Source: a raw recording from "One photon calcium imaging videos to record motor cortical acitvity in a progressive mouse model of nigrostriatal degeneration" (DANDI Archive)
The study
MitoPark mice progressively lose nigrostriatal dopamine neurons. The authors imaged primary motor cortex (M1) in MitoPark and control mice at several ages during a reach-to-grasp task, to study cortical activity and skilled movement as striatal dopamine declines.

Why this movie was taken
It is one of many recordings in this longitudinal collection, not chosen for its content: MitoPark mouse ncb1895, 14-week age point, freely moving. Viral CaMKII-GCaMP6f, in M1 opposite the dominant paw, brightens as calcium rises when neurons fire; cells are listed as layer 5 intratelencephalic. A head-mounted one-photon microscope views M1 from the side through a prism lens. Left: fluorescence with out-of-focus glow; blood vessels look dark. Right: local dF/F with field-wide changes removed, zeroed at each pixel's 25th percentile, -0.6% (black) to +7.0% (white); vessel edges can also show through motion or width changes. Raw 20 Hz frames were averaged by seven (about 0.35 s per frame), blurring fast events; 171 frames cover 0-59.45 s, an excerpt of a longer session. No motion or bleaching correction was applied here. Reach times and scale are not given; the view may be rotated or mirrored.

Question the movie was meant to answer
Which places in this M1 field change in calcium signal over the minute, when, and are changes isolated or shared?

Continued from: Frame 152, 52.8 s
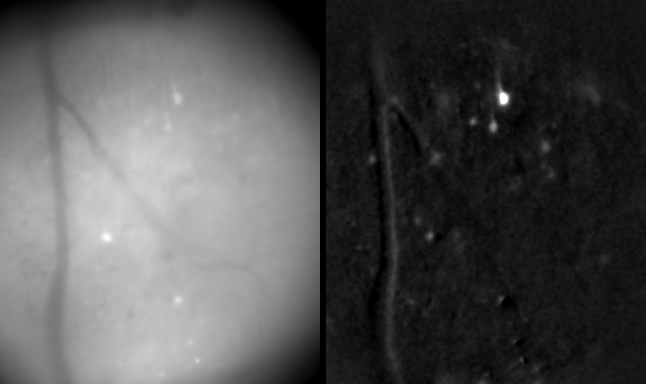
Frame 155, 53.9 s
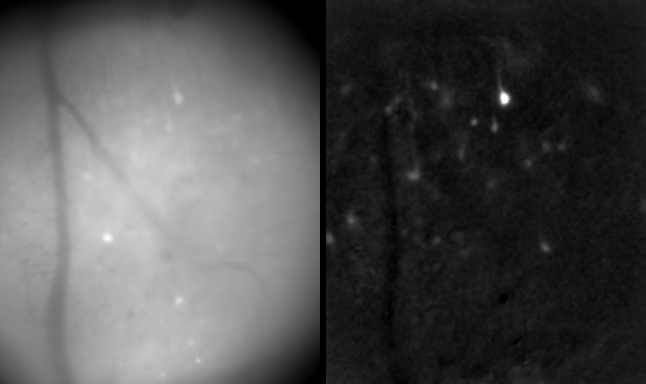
Scattered layer 5 neurons start weakly while the leading near-pia neuron keeps firing. That teardrop-shaped soma remains by far the brightest, but its presumed apical dendrite weakens distally, so spiking may be starting to ease. Its deeper partner dims steadily from 53.2 s, so their paired onset did not lead to equally sustained firing.

From 53.5 s, a neuron between the large vessel and oblique branch emerges; by 53.9 s its soma is clear, in raw fluorescence too, with a long, thin process directed pia-ward. A cell across the vessel rises alongside it, and a deeper neuron appears at 53.5 s and persists. Weaker spots join by 53.9 s. These starts on both sides of the vessel are no more numerous than independent cells would give, so distributed input is possible but not shown.

The formerly dark cell fades close to baseline, and the deep cell is a dark disc from 53.2 s, in its low range. The blurred spot beside the branch disappears by 53.5 s, leaving brief activity or movement possible.

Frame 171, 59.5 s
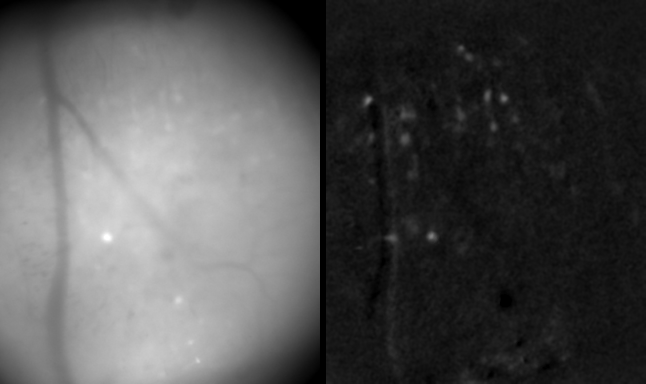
Overlapping bursts peak and fade among layer 5 neurons, ending the minute with weaker, scattered activity. By 54.9 s the neuron between the large vessel and oblique branch brightens along its whole presumed apical dendrite, the leading near-pia cell's deeper partner rebounds, and a cell across the oblique branch peaks. All fade after 55.6 s, as does the leader, whose dendrite drops out before its soma, consistent with faster clearance from a thin process once spiking eases.

At 56.7 s a near-pia neuron that was part of the blurred group at 39 s is lit again with its process, and a far-side cell brightens to about 57 s. The formerly dark cell, a dark disc at 54.9-56.0 s, is active again by 56.7 s and strongest around 58.4 s, so it joins late. The deep cell stays in its low range.

At 59.5 s new spots appear, but paired vessel edges show movement, so those near the vessel are uncertain. Over the minute, groups of cells overlap for seconds, their membership varies and neighbours often diverge. Their starts coincide no more than independently timed bursts would, so shared input is not demonstrated, and without reach times or controls neither movement nor dopamine loss can be assigned.

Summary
Layer 5 pyramidal neurons in M1 fired as a changing population, each in its own bursts. Cortical and thalamic inputs are known to drive such cells; spiking opens calcium channels and brightens GCaMP6f. Several somata were active at 0 s. Activity then turned over cell by cell, with overlapping groups at about 2, 8, 13, 16, 26-30, 36, 38-42, 44-45, 50-51 and 53-55 s, separated by sparser moments such as 24.5 and 47.6 s. The same neurons often returned: the tight row's leader fired in the first seconds, at 42 s and from 52 s, and one near-pia cell at 36, 40 and 45 s. Most bursts rose within about a second and fell smoothly with time constants of about 2 s (most 1.6-2.9 s; longer in the deep and formerly dark cells), so slow falls need not mean tapering firing. Presumed apical dendrites often lit with their somata, probably through back-propagating or dendritic spikes. Activity was weak and scattered by 59.5 s.

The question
Partly answered. Changes occurred in scattered somata and their processes, mostly toward the presumed pia and along the oblique branch, with some at the far side, across the large vessel and deeper. They overlapped but never involved the whole field. Across some 80-90 sites, burst starts coincided no more than if each cell's timing were shifted at random, and only immediately adjacent sites tended to rise together, where overlapping glow could contribute. The largest local excess was at 25-27 s (about 17 starts, nine expected); one small shared event could still be hidden. The 44.4 s frame shows divergence: a near-pia cell dominates while the formerly dark cell is below baseline. Sites along the vessel remain uncertain because its edges shift (14.3, 59.5 s). Removing field-wide changes could hide truly global activity. Without reach times or matched controls, behaviour and dopamine loss cannot be linked.

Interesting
1. The deep cell and the formerly dark cell kept slow states (0, 21.3, 44.4, 59.5 s). They can look opposite, but their correlation over the minute is weak (about -0.15) and no greater than chance, and both were bright at 30.1 s. Different inputs, intrinsic persistent firing or slow calcium handling with unusual indicator expression could explain the slowness. I am confident in the slow states, not in opposition. The full, motion-corrected session and cell-attached recording would test this.

2. Dendritic signal disappeared before somatic signal (9, 14, 31 and 55 s). Relative to its own peak, the process usually fell to half in about 0.7-1.4 s and the soma in 1.4 s or more, so poor detectability alone is unlikely. Faster clearance from a thin process or weaker spike invasion could explain it; in visual cortex layer 5, many somatic calcium events attenuate along the apical dendrite (PMC6974354). The sequence is fairly certain, the cause is not. Two-photon imaging with somatic recording would separate these.

3. The large vessel's dark contrast weakened by about a tenth toward 31 s and returned by about 53 s, without a clear change in width. Blood absorption or focus fits better than narrowing, and the course did not follow mean neuronal activity. Confidence is low. Labelled plasma, diameter measurement and head acceleration recordings would test it.

